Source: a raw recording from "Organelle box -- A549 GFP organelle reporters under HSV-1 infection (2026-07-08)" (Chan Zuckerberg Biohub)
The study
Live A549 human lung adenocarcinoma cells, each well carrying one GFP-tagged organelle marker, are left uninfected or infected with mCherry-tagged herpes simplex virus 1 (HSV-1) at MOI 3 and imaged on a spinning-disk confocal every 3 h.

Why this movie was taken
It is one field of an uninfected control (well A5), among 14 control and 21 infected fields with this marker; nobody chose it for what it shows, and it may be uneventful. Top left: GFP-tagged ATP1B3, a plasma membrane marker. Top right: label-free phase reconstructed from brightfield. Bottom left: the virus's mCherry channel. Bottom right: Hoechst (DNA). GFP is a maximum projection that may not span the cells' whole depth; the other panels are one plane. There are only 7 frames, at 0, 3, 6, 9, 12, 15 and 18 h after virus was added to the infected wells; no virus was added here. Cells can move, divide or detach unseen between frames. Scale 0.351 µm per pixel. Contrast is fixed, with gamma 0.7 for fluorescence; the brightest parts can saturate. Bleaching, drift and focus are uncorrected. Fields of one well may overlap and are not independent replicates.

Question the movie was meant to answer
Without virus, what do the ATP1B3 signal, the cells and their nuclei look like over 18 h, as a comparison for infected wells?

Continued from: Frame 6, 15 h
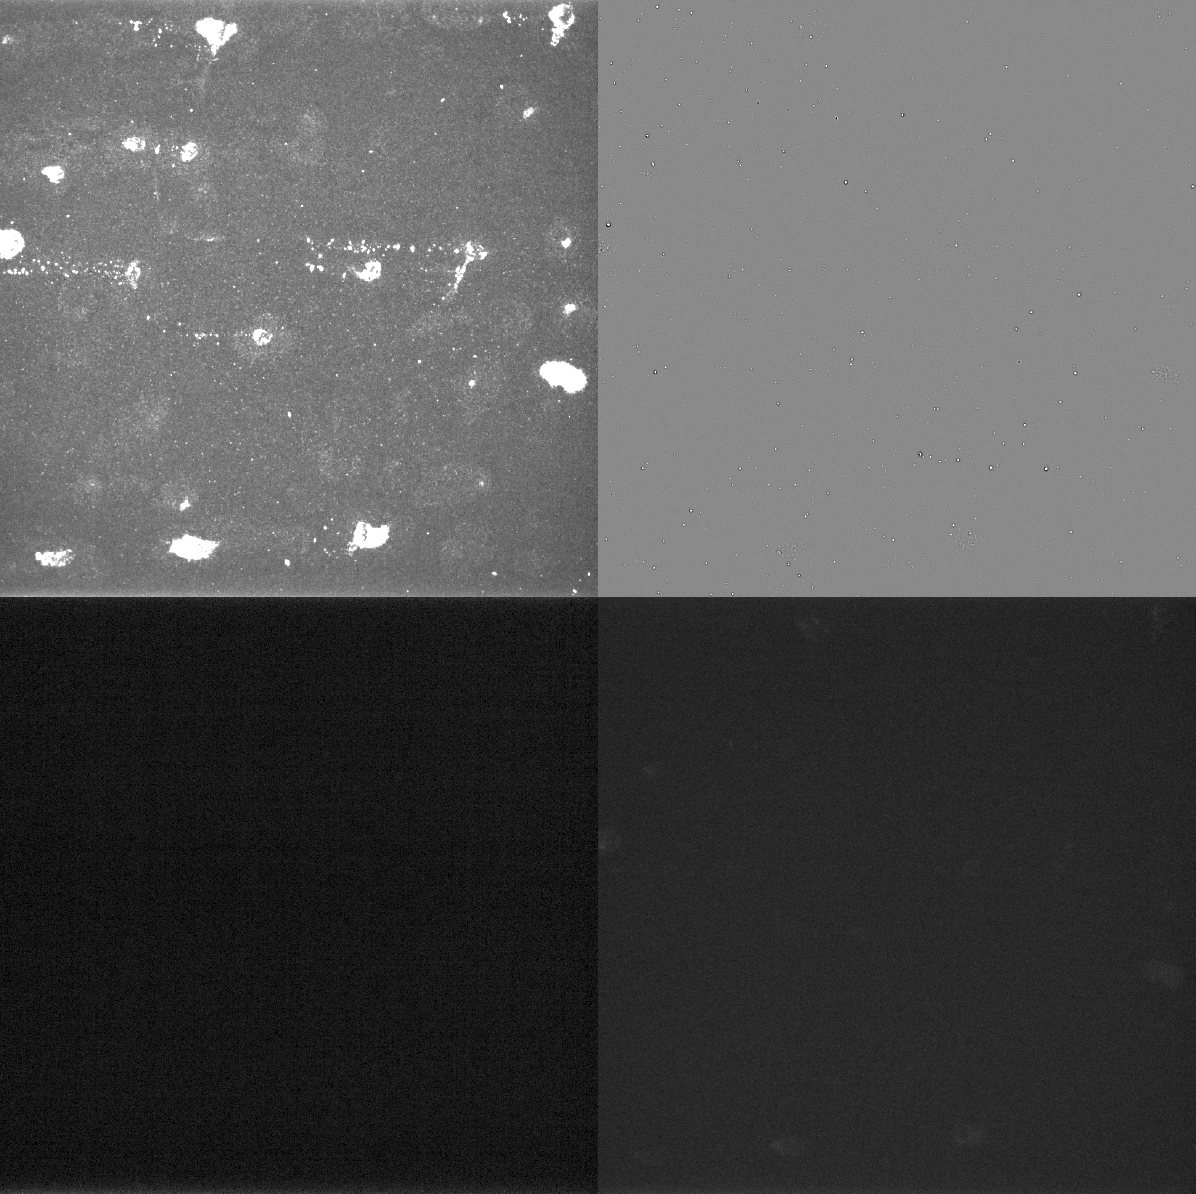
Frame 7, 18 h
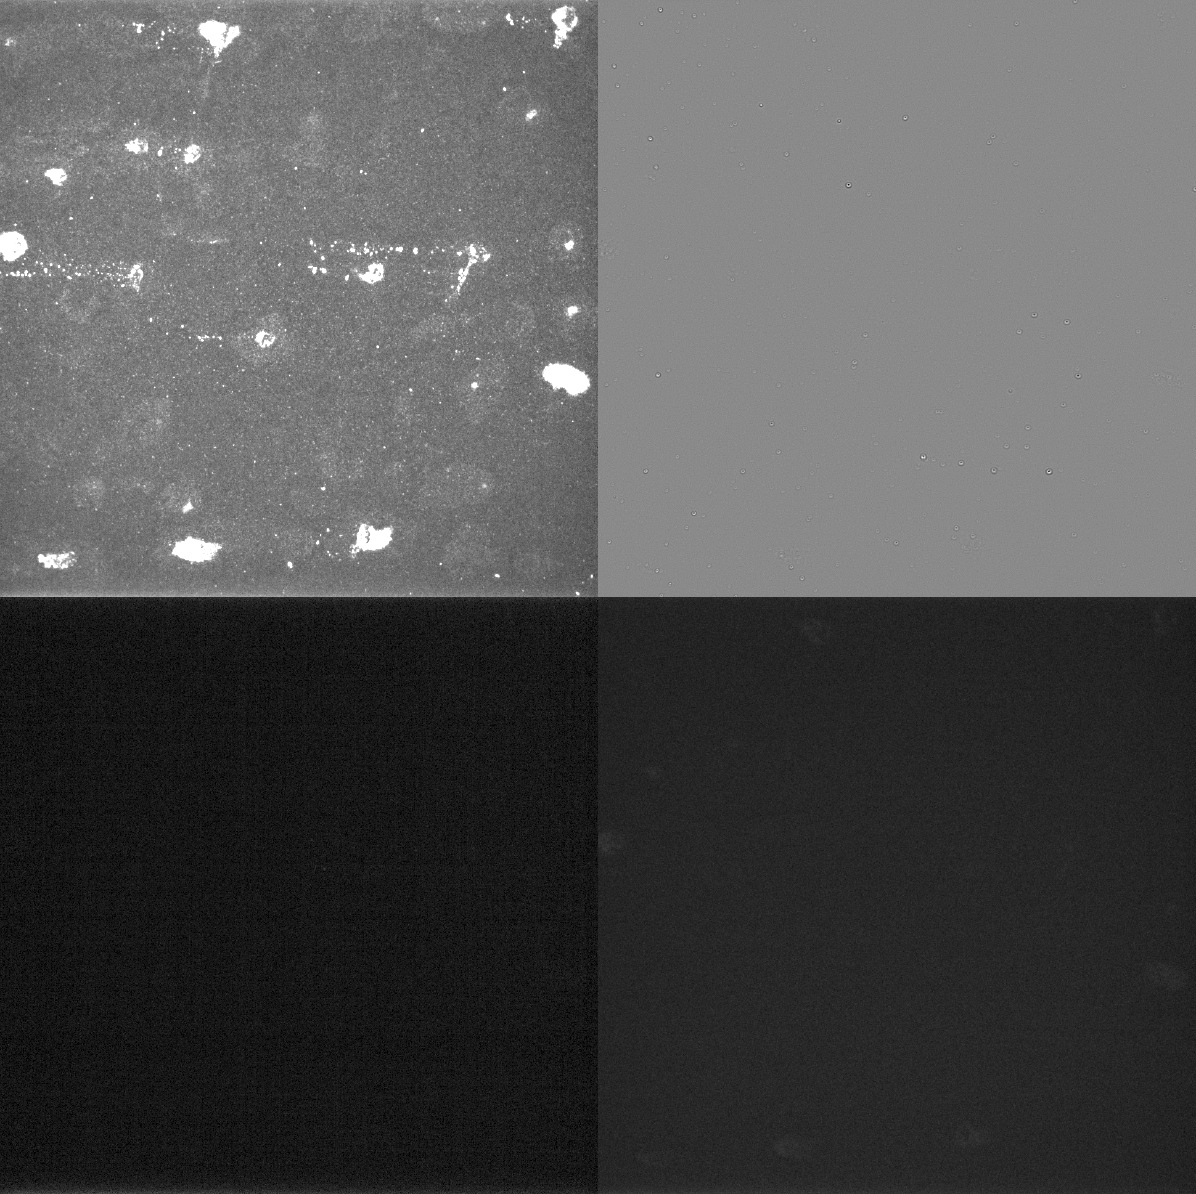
The ATP1B3-positive membrane ends the 18 h much as it began, as inert material stuck to the substrate. Patches and puncta rows keep their outlines and spacing, apart from a shared shift of about a micron, which is stage drift. A faint thread below the puncta between two upper patches is dimmer but still present, with its bead in place, so no piece of attached membrane is seen to come loose. A loose particle in the open space below the puncta rows has gone and others have appeared, as debris that never attached would do.

The mCherry channel gains weak signal on the fixed material: several puncta of the longest row, and more faintly some large patches, rise just above noise. Phase sharpness drops over the same interval, so a focal change revealing autofluorescence or bleed-through is the likeliest cause; without virus this cannot be infection. The Hoechst smudges near the lower edge are no better defined than before, so nothing suggests condensing DNA.

With no spreading, division or recolonisation seen, this field serves as a control for debris and autofluorescence, but not as a baseline for healthy A549 membranes or nuclei. Why cells are so sparse, and what the stationary halos are, remains unresolved.

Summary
ATP1B3 helps the Na⁺/K⁺-ATPase α subunit fold and reach the plasma membrane, so in healthy A549 cells it should outline spread, touching neighbours, as it does in another field of this well. Here it marks isolated patches, rows of puncta and faint halos from 0 h, so whatever left them happened before imaging. They are probably membrane and residual cell material stuck to the substrate after cells detached or died.

Between 0 and 3 h unsaturated patches and background brighten together, roughly 1.4-fold, while phase particles sharpen, which suggests a focal change more than new ATP1B3. From 3 to 18 h the patches and rows keep their outlines and spacing, with only small shared shifts from stage drift. Loose particles come and go, and clear mCherry-channel specks (3 and 9 h) disappear by the next frame; at 18 h weak mCherry-channel signal appears on the fixed puncta. Hoechst shows faint smudges over the larger patches and weak signal along the puncta rows from 3 h, but no clear nuclei and no consistent change in compactness. I saw no spreading, division or recolonisation, and no attached membrane came loose.

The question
This movie answers the question only partly. Without virus, the ATP1B3 signal here is fixed patches and puncta, unchanged in layout from 0 to 18 h, with brightness confounded by focus and saturation. Phase shows particles and some granular texture but no spread cells at any time. Hoechst shows nothing distinct at 0 h and only dim smudges later, so nuclear size, shape and number cannot be measured. The field cannot show how healthy membranes or nuclei behave, and it does not represent its well: the other field examined there holds spread cells with bright nuclei throughout. The ATP1B3 and Hoechst backgrounds here lie far above that field's cell-free gaps, so an unusual focal position may contribute. The movie does show that stuck remnants, missing cells and weak mCherry-channel signal, both on loose specks (3 and 9 h) and on fixed debris (18 h), can occur without virus, so none of these alone indicates infection.

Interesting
1. ATP1B3-positive rows share one axis. They could be membrane torn off as flow dragged cells, or broken retraction fibres, which can leave bead-like strings [PMC11473597]. A short row on the same axis lies beside a spread cell in the other field, so either is possible; I lean to shear with low confidence, while their persistence is clear. Imaging before and after medium exchange, with flow direction varied, would test it.

2. Faint halos, about 14–20 µm across, stay in place, several centred on bright patches (0–18 h). They could be footprints of detached cells or out-of-focus rounded cells. I favour footprints, with low confidence. A deeper z-stack with a viability dye, then staining for matrix and adhesion proteins, would separate these.

3. ATP1B3-GFP persists for 18 h where Hoechst is very weak: even the brightest smudges are several-fold dimmer than nuclei in the other field, and the signal also follows puncta too small to be nuclei. The patches may be largely DNA-poor remnants whose stable GFP outlasts the cell, so GFP alone would be a poor measure of survival. I have moderate confidence, because Hoechst is one plane and may miss nuclei. Hoechst z-stacks with a membrane-impermeant DNA dye, and photobleaching patches to look for fresh ATP1B3 delivery, would test it.

